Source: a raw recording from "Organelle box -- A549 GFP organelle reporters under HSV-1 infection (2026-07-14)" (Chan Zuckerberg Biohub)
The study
Live human A549 lung adenocarcinoma cells, each well carrying one of six GFP-tagged organelle markers, are filmed uninfected or infected with mCherry-tagged herpes simplex virus 1 (HSV-1) at MOI 3, on a spinning-disk confocal.

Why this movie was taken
It is one field of the uninfected control for ATP1B3, a plasma membrane marker; 17 control and 32 infected fields were filmed with it. Nobody chose it for what it shows. Top left: GFP-ATP1B3, a maximum projection that may not span the cells' whole depth. Top right: label-free phase reconstructed from brightfield, one plane. Bottom left: the virus's mCherry channel, one plane; no virus was added here. Bottom right: Hoechst (DNA), one plane. Seven frames, 3 h apart, 0 to 18 h after virus was added to the infected wells; 0.351 µm per pixel. Fluorescence is shown at fixed contrast with gamma 0.7, so the brightest parts can saturate. Bleaching, drift and focus are not corrected. Cells can move, divide or detach unseen between frames, and fields of one well may overlap.

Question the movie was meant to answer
Without virus, how do the ATP1B3 signal, the cells and their nuclei look over 18 h, as a baseline for the infected wells?

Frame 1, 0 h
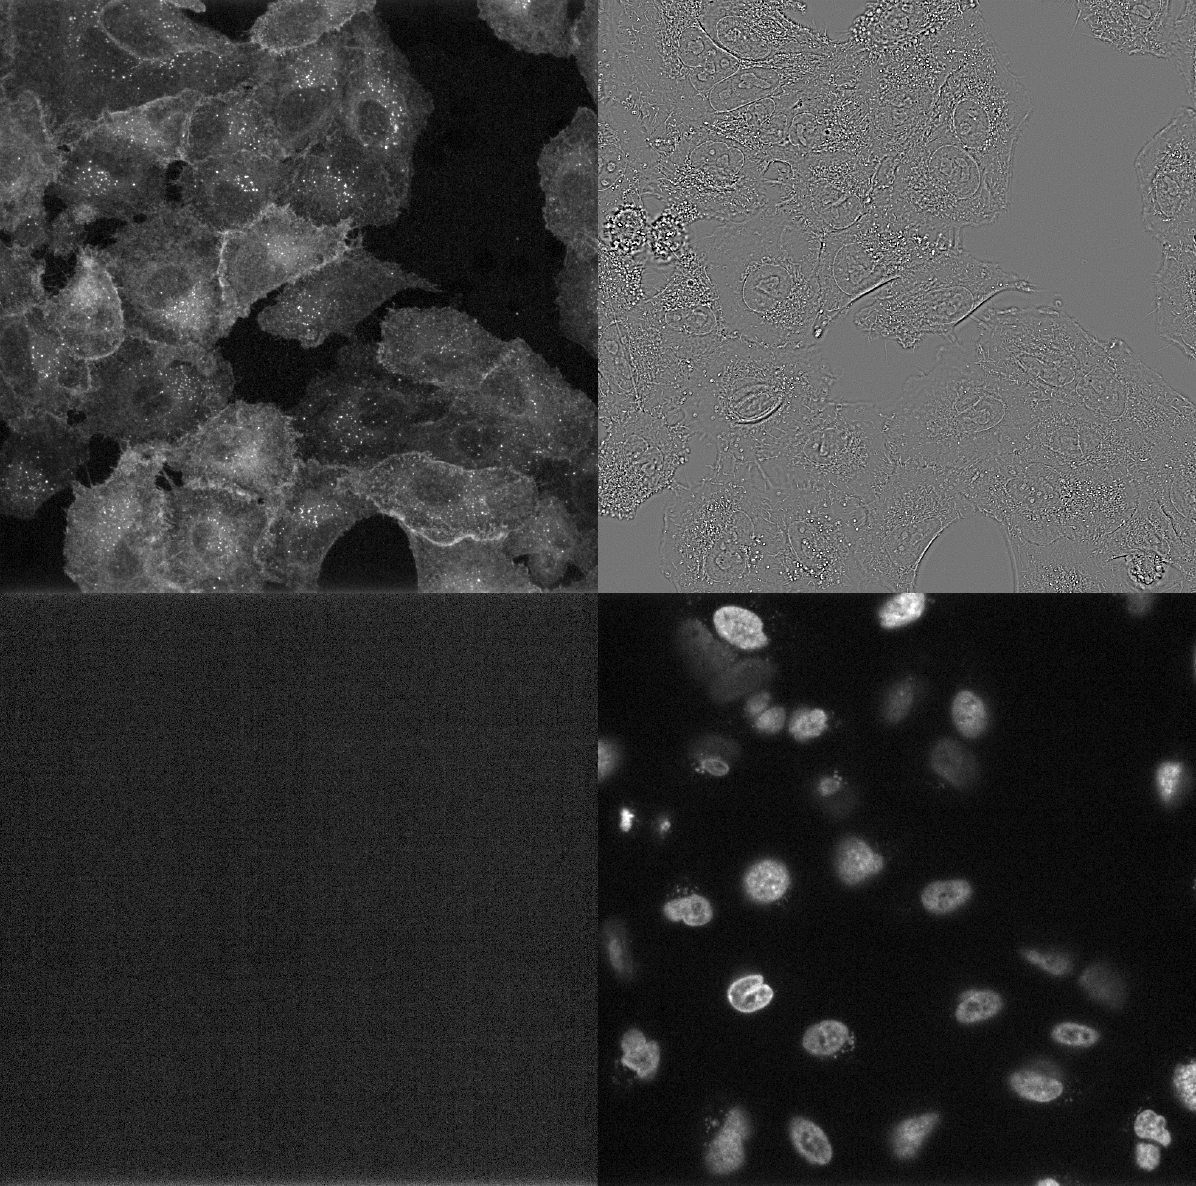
These A549 cells, a flat lung epithelial line, carry GFP on ATP1B3, the β3 subunit of the Na⁺/K⁺-ATPase. From other work, β subunits help the catalytic α subunit fold, leave the ER and reach the surface (PMC8192048), where the pump exports three Na⁺ and imports two K⁺ per ATP. The marker therefore reports the plasma membrane and the traffic feeding and recycling it. HSV-1 remodels host membranes and nuclei, so this uninfected field shows what the cells do unaided.

At 0 h the cells form spread, sub-confluent islands with free edges. ATP1B3 outlines cell contacts, ruffled margins and fine spiky protrusions. It also marks many puncta, often clustered beside dark nuclei, which are probably endosomes or lysosomes, and its level varies between cells. The diffuse signal over cell bodies probably includes upper and lower membranes collapsed by the projection.

Most nuclei are oval, with textured chromatin and dark nucleolar gaps; several are lobed or cleft, so irregular shape here needs no virus. No clear mitotic figure is visible. Small Hoechst dots beside some nuclei may be dye in lysosomes or DNA fragments. Two rounded, granular cells with compact, bright DNA are probably dying, giving a baseline of death. A third rounded cell, at the lower right, differs: its small nucleus is not condensed and lies against its neighbour's, so it may be a daughter finishing division. The mCherry channel holds only background, as expected.

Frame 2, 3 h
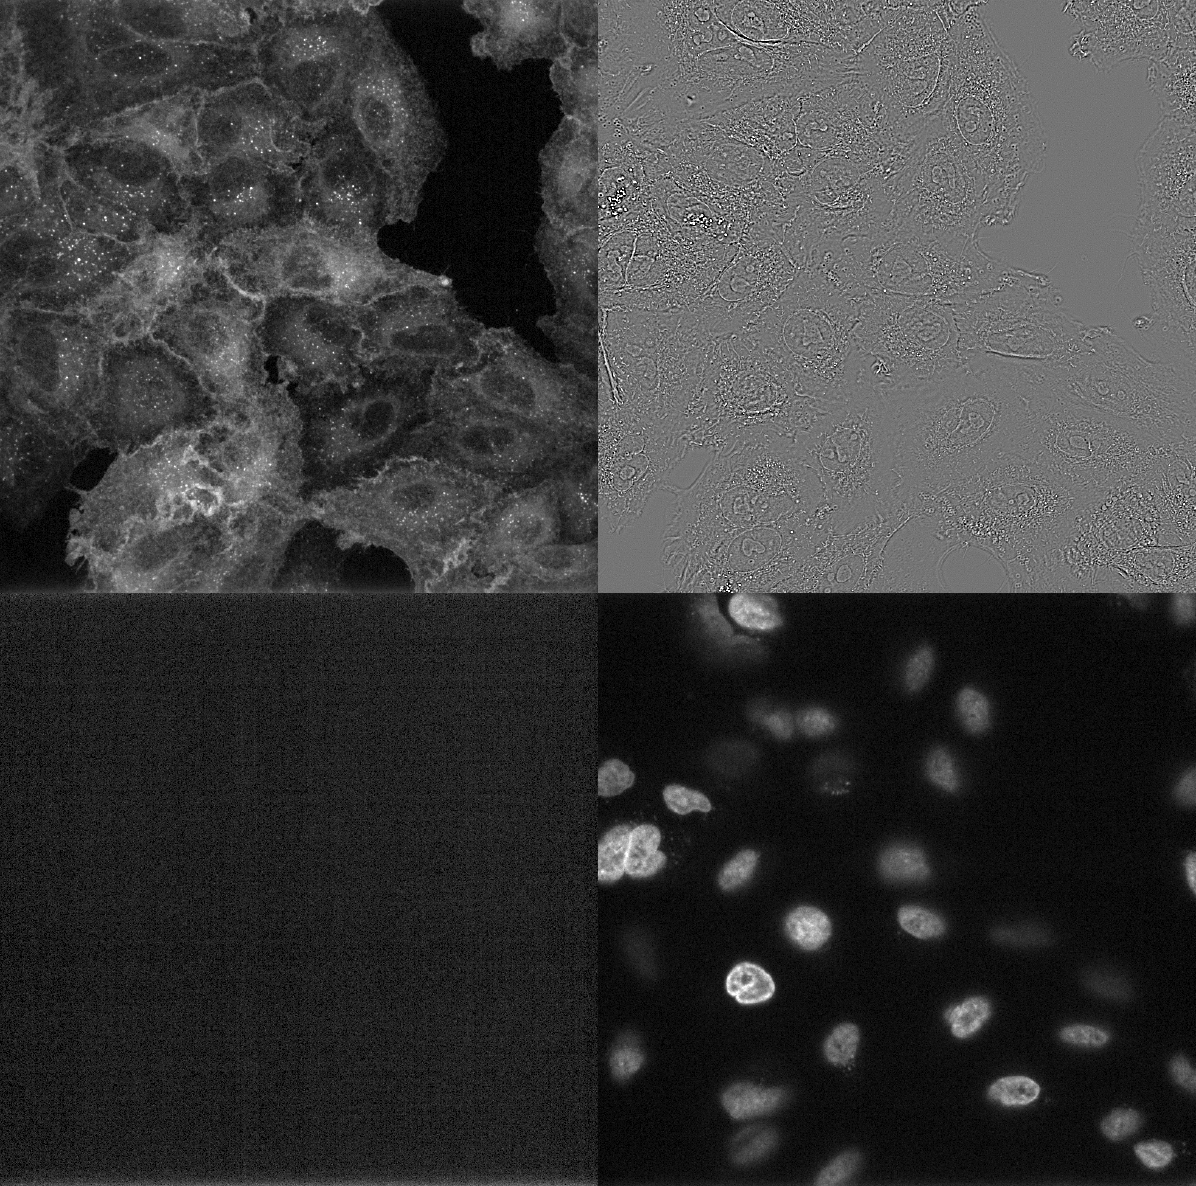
The uninfected cells are spreading and migrating into free space. The opening in the middle of the island has shrunk to a few small holes, the arch-shaped gap below is smaller, and cells across the large gap have advanced toward the island. Actin-driven lamellipodia probably power this, with neighbours making new contacts where they meet; ATP1B3 marks the ruffled fronts and the contacts. The rounded cell at the lower right has flattened: two nuclei there now sit apart in separately outlined cells, as expected if they are daughters spreading after a division.

In the lower-left cells ATP1B3 now outlines bright, folded, ring-like membrane, probably dorsal ruffles that could take up fluid by macropinocytosis, though overlapping cell edges would look similar. Puncta persist but stand out less in many cells; a change in trafficking or in focus could explain that.

The bright-rimmed cleft nucleus survives with its fold reshaped, so deep folding here is not a sign of imminent death. The two compact DNA masses are gone from the Hoechst plane, while granular material remains nearby in phase, so the dying cells may have fragmented, moved or been engulfed. No mitotic figure is visible, and mCherry stays at background.

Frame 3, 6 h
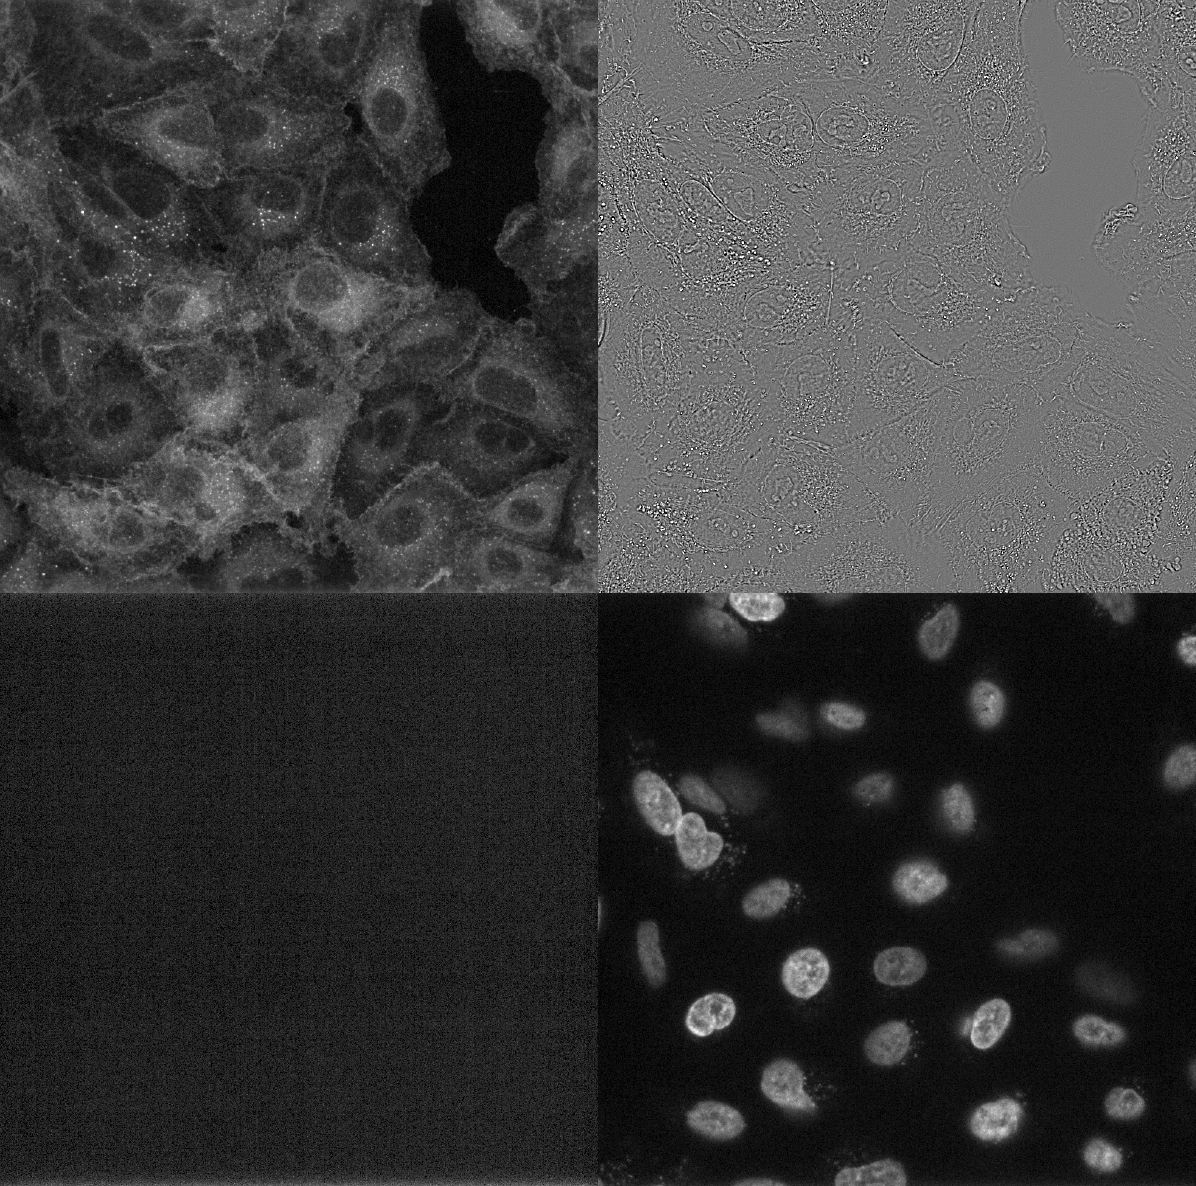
The uninfected cells keep closing free space. Both fronts have advanced into the large gap, one cell pushing a broad, ruffled lobe across from the far side. The small holes inside the island have sealed, and the arch-shaped gap is nearly filled. Nuclei have shifted as cells migrate and rearrange.

The bright folded rings of ATP1B3 are gone from the lower-left cells; such a short life fits dorsal ruffles, though moving overlaps could also do this. Bright ATP1B3 puncta have thinned across the layer, to about two thirds of their 0 h density or less, and sharp cell edges have weakened. Other uninfected fields show the same early loss, so it is probably not peculiar to these cells; less endosomal ATP1B3, focus or bleaching could each contribute. Several cells show ATP1B3 concentrated on one side of the nucleus, probably Golgi and recycling endosomes, although a focus change could reveal it too.

Hoechst dots appear beside more nuclei, often on the side rich in ATP1B3. That favours dye trapped in lysosomes over scattered DNA fragments, without proving it. The cleft nucleus persists as two lobes with a less bright rim, and a heart-shaped nucleus has moved with its neighbour. No mitotic figure or newly compacted nucleus is evident, and mCherry stays at background.

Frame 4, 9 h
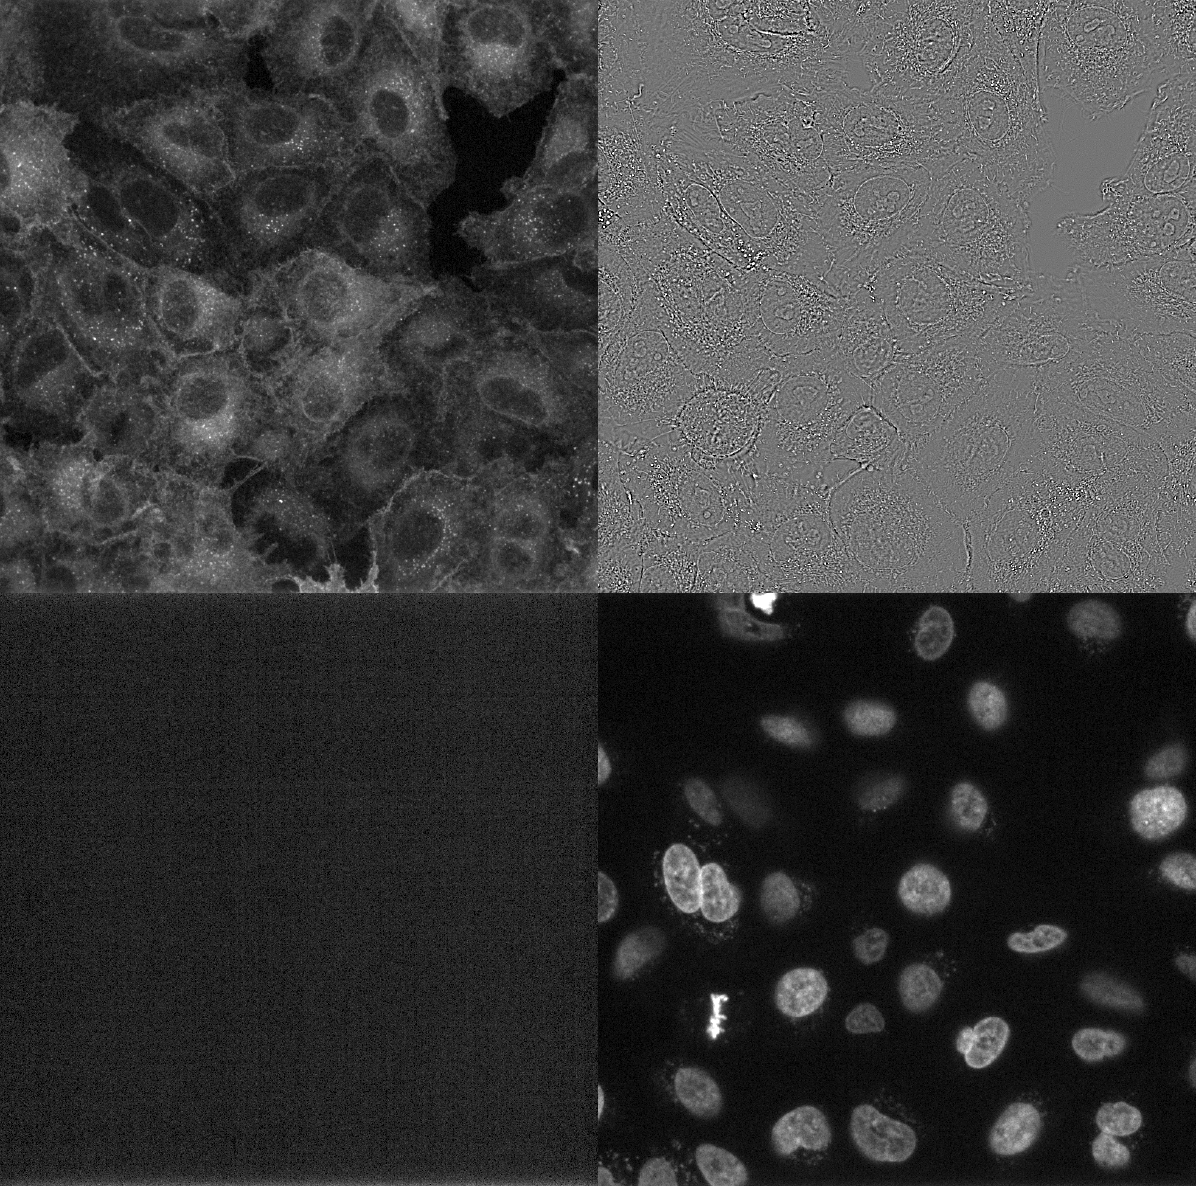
The uninfected cells are now cycling as well as migrating. One cell is in mitosis: its chromosomes form a narrow, intensely Hoechst-bright plate, seen edge-on as in metaphase, inside a rounded cell with a sharp phase outline. A two-lobed nucleus lay in this spot at 6 h, so it is probably the same cell; if so, that folding did not prevent mitotic entry. Near the field's centre, two small, dim nuclei in compact cells now lie where one oval nucleus was, probably daughters of a division completed between frames.

At the top edge, a saturated DNA clump beside a curved, dimmer nucleus could be a dying cell's condensed chromatin or mitotic chromosomes; the field cuts it off.

Cells on both sides have narrowed the large gap, although small openings have appeared elsewhere, as expected when moving cells pull on or retract from neighbours. ATP1B3 still marks contacts, ruffles and perinuclear puncta, and mCherry stays at background.

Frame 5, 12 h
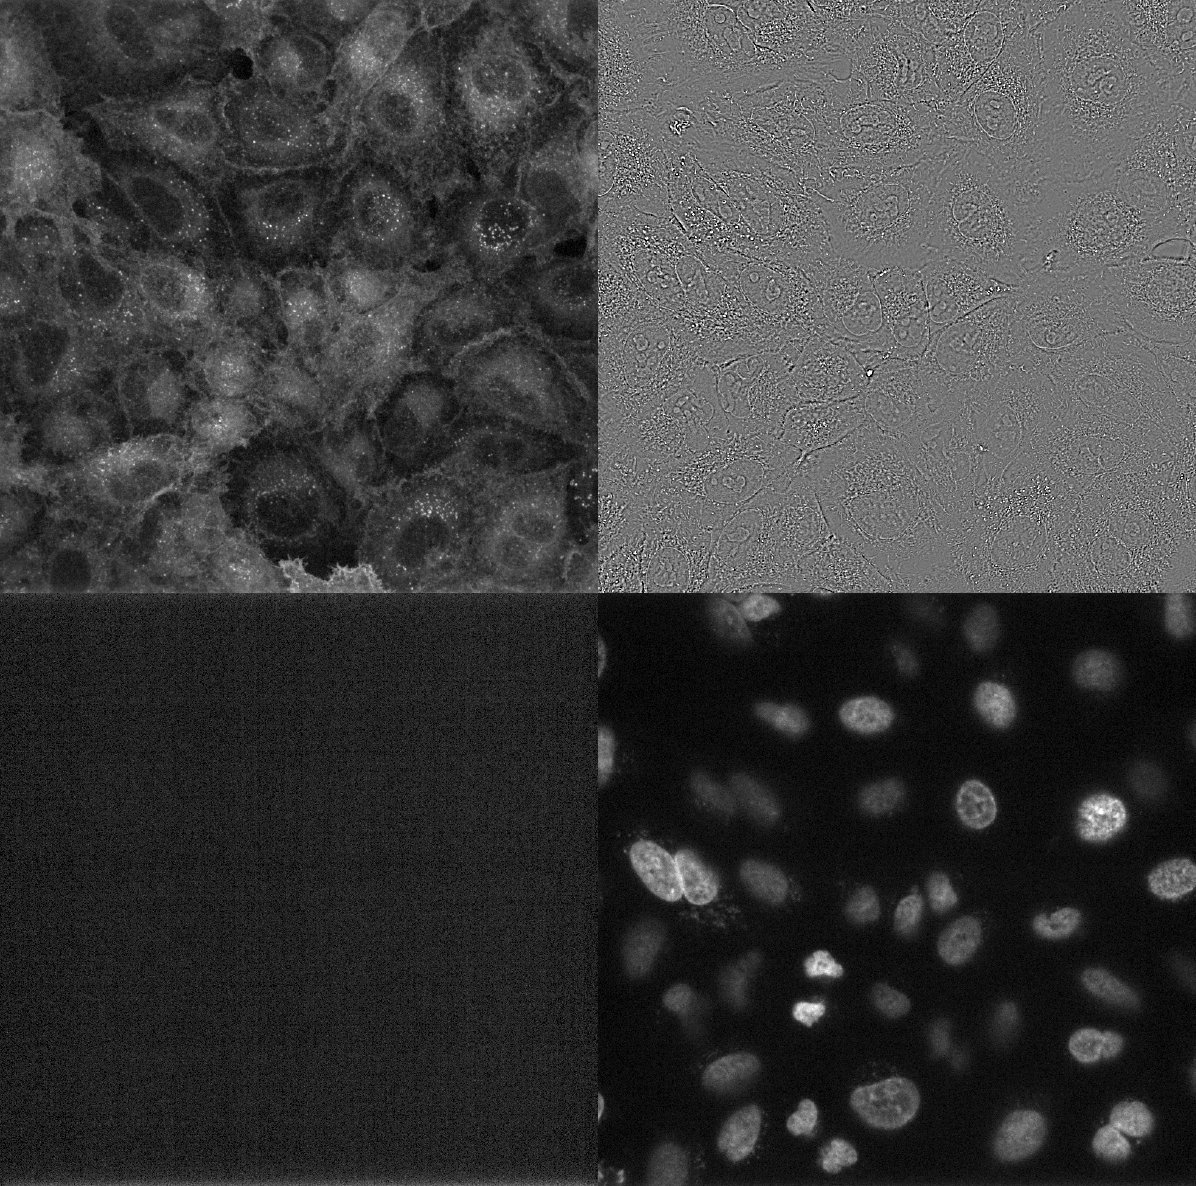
The uninfected cells have gone through a burst of division while nearly finishing gap closure. Below the centre, two small, bright, irregular nuclei replace one large oval nucleus; their compact chromatin fits daughters in telophase or very early G1. At least five similar replacements are probable, among them a pair near the centre, a lobed pair where a large notched nucleus lay at 9 h, and two dim nuclei beside the former metaphase plate. The earlier probable daughters have moved apart. The saturated clump at the top edge has given way to an interphase-like nucleus, favouring mitotic chromosomes over death.

Compact new daughters look bright in ATP1B3, probably because more membrane stacks per area in thick cells. Cells from both sides have met across the large gap, leaving slits. One of these cells has coarse, bright chromatin, perhaps entering prophase, and ATP1B3 puncta gathered around and over its nucleus; a second coarse-textured nucleus lies at the right edge. mCherry stays at background.

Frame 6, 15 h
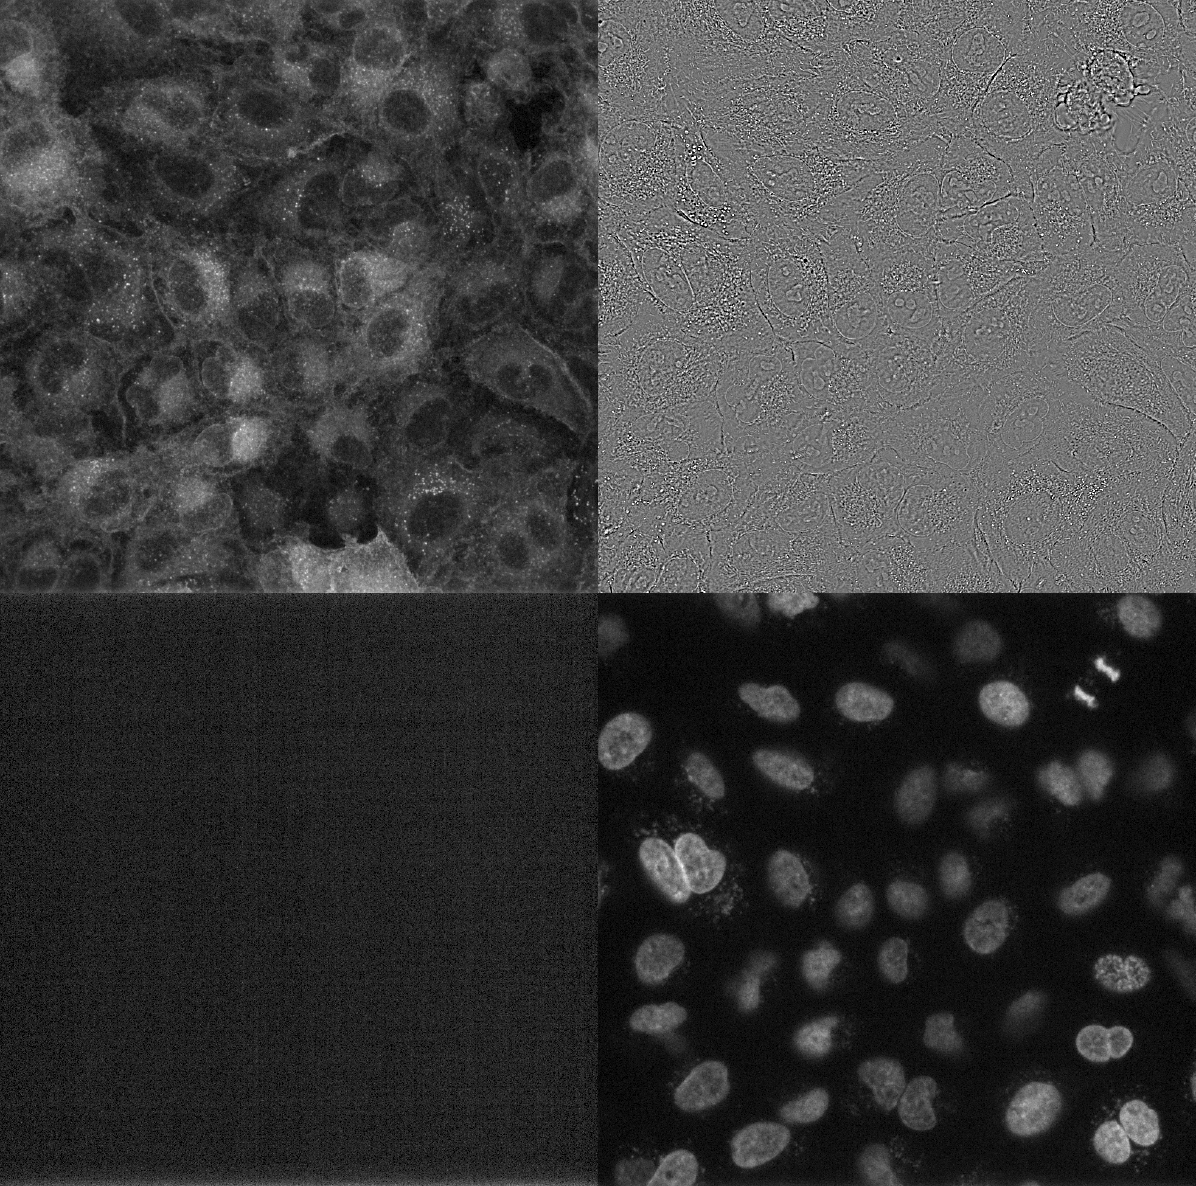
The uninfected cells are still dividing, and one is caught separating its chromosomes. Near the upper right, a large interphase nucleus at 12 h is now two parallel, intensely condensed Hoechst bars, late anaphase or telophase, and phase shows two rounded, blebbing halves, so cytokinesis is probably under way. An opening in the ATP1B3 layer beside them probably formed as the cell rounded up.

The suspected prophase nucleus has given way to two adjacent smaller nuclei, supporting that reading, and the second coarse nucleus at the right edge has probably become a close pair too. A large lower nucleus has likewise probably become a pair. The bright daughters from 12 h have enlarged and dimmed as chromatin decondensed in G1; each has ATP1B3 concentrated beside its nucleus, probably rebuilt Golgi and recycling membranes, though thick cytoplasm could contribute.

At the right, a cleft nucleus has developed coarse chromatin clumps, probably prophase, in a cell with a sharp ATP1B3 border that may be starting to retract. Several closely paired or lobed nuclei persist without dividing. mCherry stays at background.

